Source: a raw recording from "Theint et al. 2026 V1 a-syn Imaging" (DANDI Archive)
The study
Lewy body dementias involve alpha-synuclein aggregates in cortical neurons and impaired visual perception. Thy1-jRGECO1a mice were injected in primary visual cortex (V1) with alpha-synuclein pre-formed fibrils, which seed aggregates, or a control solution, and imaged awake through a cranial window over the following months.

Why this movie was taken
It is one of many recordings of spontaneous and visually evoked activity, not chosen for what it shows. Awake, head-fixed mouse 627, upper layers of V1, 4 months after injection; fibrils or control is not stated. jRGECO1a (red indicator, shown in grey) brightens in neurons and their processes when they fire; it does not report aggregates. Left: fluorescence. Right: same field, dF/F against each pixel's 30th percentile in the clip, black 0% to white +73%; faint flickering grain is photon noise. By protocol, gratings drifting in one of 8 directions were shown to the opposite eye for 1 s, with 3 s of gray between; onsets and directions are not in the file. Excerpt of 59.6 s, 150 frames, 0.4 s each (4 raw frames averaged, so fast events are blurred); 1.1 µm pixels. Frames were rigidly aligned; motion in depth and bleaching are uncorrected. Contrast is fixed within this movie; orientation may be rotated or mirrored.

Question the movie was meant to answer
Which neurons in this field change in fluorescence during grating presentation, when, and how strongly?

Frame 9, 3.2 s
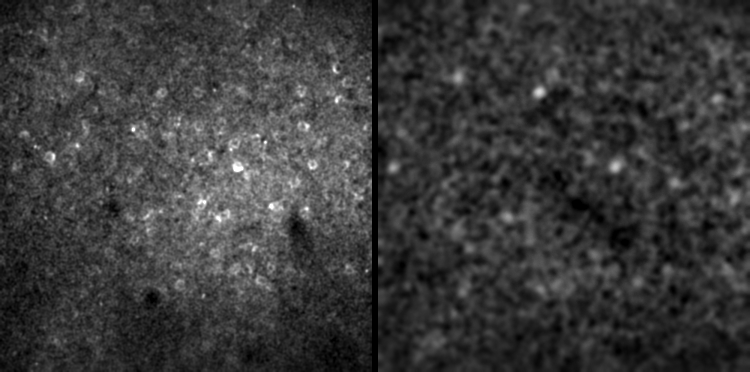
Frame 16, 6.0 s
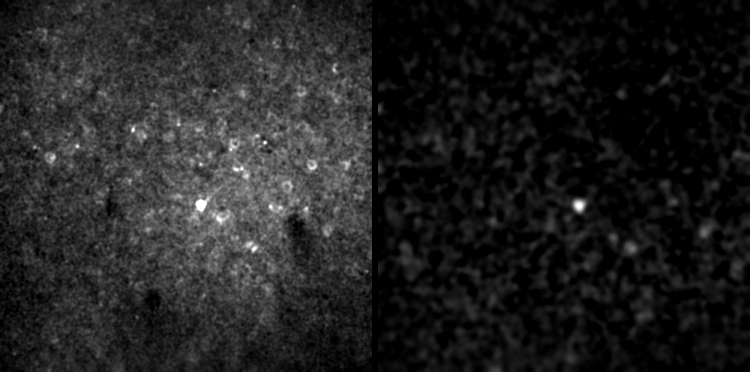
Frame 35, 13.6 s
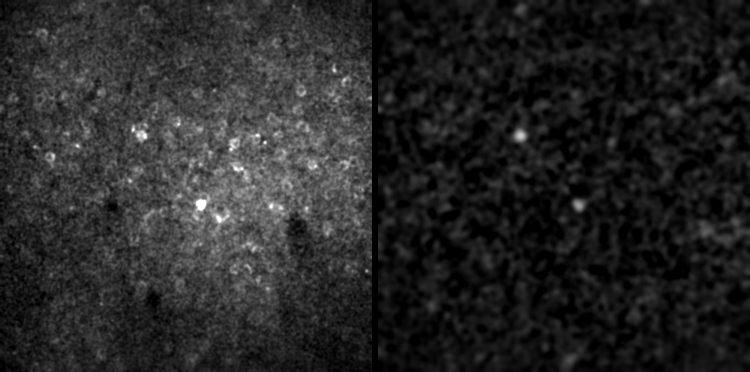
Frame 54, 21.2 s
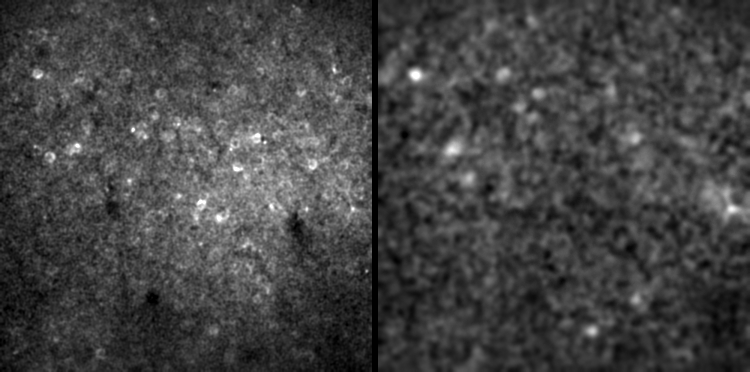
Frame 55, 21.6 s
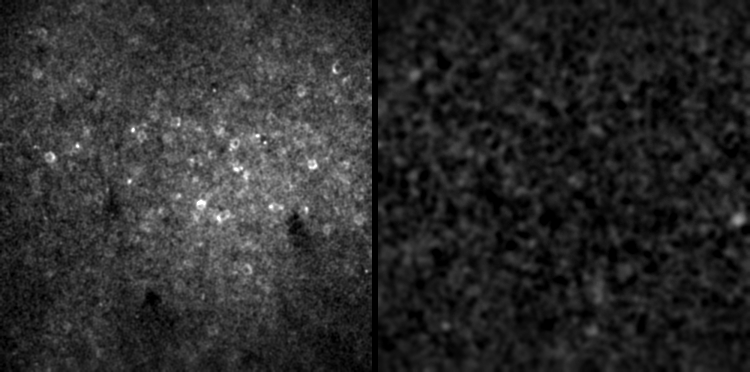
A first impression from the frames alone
Central soma's burst strength seems to repeat every 32 s (eight 4 s cycles), as if it follows a fixed sequence of eight stimuli. From the frames and notes: its six strongest bursts (6.0, 14.0, 26.4, 38.4, 46.4, 58.0 s) form three pairs about 32 s apart: 6.0/38.4, 14.0/46.4 and 26.4/58.0 s. The 22.4 and 54.4 s bursts (each about 50%) also match. The match is imperfect, since 18.0-18.4 s is about 48% and 50.4 s about 31%. From the background: eight directions at 4 s each last 32 s. Inference: if directions were shown in a fixed repeated order, this late response would be modulated by direction, although the cell fires in every cycle. That would qualify the summary's view that it is not strongly selective, and would allow relative direction to be recovered without the log. The pattern was found after the fact, covers fewer than two full sequences, and a simpler strong/weak alternation could mimic part of it.

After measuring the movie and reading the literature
Visual responses repeat every eight stimuli, another mouse
In one other mouse the set of responding visual neurons repeats after every eight stimuli, as if the eight grating directions came in a fixed order, but in the movie in question one cell's varying burst size does not establish such a repeat.

Three tests this claim needs could not be run: comparison with the stimulus log, folding of the full 150 s recording, and tracking of this cell in the animal's other recording. A fourth, calibration of my population test on dark-screen movies, came out against a strong claim for this movie.

The central neuron fires once in each of 15 four-second cycles, in bins 4-6 of ten. Its peaks vary from 25 to 70% dF/F, and the six strongest fall where the reader put them. Of 7 pairs eight cycles apart, 3 agree within two points; the others differ by 11-20. Lag 8 gives the best correlation (r=0.62), but p=0.07, or 0.35 if any lag might have been picked. Other measures give p=0.02-0.15. The left panel saturates in this soma and a rim measurement shows nothing; the right panel is usable but clips at 58 s.

The population can test the supposed order better than one cell. In mouse 13 the pattern of active sites recurs eight cycles later in 7 of 7 pairs, which are 7 of the 8 most similar of 105. Pixel noise 80 frames apart is uncorrelated, so frames are not repeated, and frame averaging, alignment or baseline cannot create a 32 s site-specific repeat. A fixed order of eight is the simplest reading for that one recording; that direction is the variable is inferred.

In the movie under test the evidence is mixed. With the central soma excluded, 99 sites give 0.18 at lag 8, above all other lags 1-11, with 5 of 7 pairs positive, and the phase-by-lag map peaks at exactly 80 frames. But all-site left-panel tests are negative (p=0.40 and 0.66), only 4 of the 11 most similar cycle pairs are lag 8, and the same test gives p=0.006 in a movie with no gratings at all. I hold a fixed order here at about 55%, leaning on the sister mouse. The repeat is not established in the second recording of mouse 627 and absent in mouse 909: 1 clear case among 3 other grating movies.

The central burst lies about 0.8-1.2 s before the window with the possible repeat, and the population shows no repeat in the burst's own bins. So direction modulation of this late burst is unproven, about 40%.

The source paper could not be opened and the record gives no order. The nearest paper opened, PMC8397766, used a repeated grating sequence with known order. What is left is practical: mouse 13's trials can be sorted into eight relative stimulus identities without a log. This is a protocol property, not new biology.

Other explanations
1. Chance, or strong/weak alternation picked out after the fact, in the central soma: about 50%. For: lag-1 r about -0.5, lag-7 about -0.7, lag-10 about +0.5; p=0.35 over lags. Against: within-parity shuffle still leans to lag 8, p 0.04-0.13.
2. Order randomised, or too few tuned cells to show it, in this recording: about 45%. For: poor test calibration and the dark-screen positive, two of seven pairs about zero. Against: exact 80-frame maximum.
3. Behavioural state shared by some cycles: possible in this movie. Cycles 4, 6, 10 and 12 resemble one another whatever their lag. Running, pupil and arousal are not in the file.
4. Saturation or neuropil made the burst ranking: about 10%. The left panel is unusable; the right panel keeps the ranking after ring subtraction.
5. Repeated or spliced frames in mouse 13: about 1%. High-pass pixel noise correlation at lag 80 averages 0.001, maximum 0.048, like neighbouring lags 79 and 81.
6. Processing: averaging 4 raw frames, alignment, smoothing and the fixed 30th-percentile baseline have no 32 s period and cannot make mouse 13's site-specific repeat. The 59.6 s excerpt limits every lag-8 estimate to 7 pairs, and contrast clipping does affect the central soma.

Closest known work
Nearest: PMC8397766 (passages opened): mouse V1 two-photon, 8 repeats of a 12-orientation grating sequence, with stable tuning. Same: repeated sequence and repeating responses. Differs: the order was known. What is left as new: only that one deposited recording (mouse 13) reveals such a repeat without its log.
PMC6448874 (passages opened): eight grating directions, a random order in each repetition; the opposite practice.
PMC4537103 (passages opened): brief grating flashes evoke a late orientation-selective V1 response lasting about 2 s, not evident in LFP for flashes over 200 ms. Here gratings last 1 s, there is no onset log and tuning of the late burst is unproven.
PMC6181368 (passages opened): Thy1-jRGECO1a V1 cells are tuned to eight grating directions; no order inference.
PMC10959658 (abstract only): population geometry encodes known stimulus rotation.

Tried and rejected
Left-panel amplitude (saturated) and rim ROI (neuropil, lag-8 r -0.40 to 0.26): not usable. Left-panel detection missed the central soma (nearest site 197,205). Whole-cycle correlation over all sites: main lag-8 p=0.66, mouse 13 p<0.001. Counting single cells with lag-8 r>0.8 did not separate lag 8 from other lags in mice 627 and 909. Cells locked to the soma's bins 5 and 6: mean lag-8 r 0.05 (9 cells) and 0.14 (6 cells). The uncorrected permutation p=0.0003 of a check is not relied on, since a check showed false positives. Unplanned: lag 5 gave p 0.000-0.05 in all 4 grating movies and not in the 2 dark ones; I have no test of what it means.

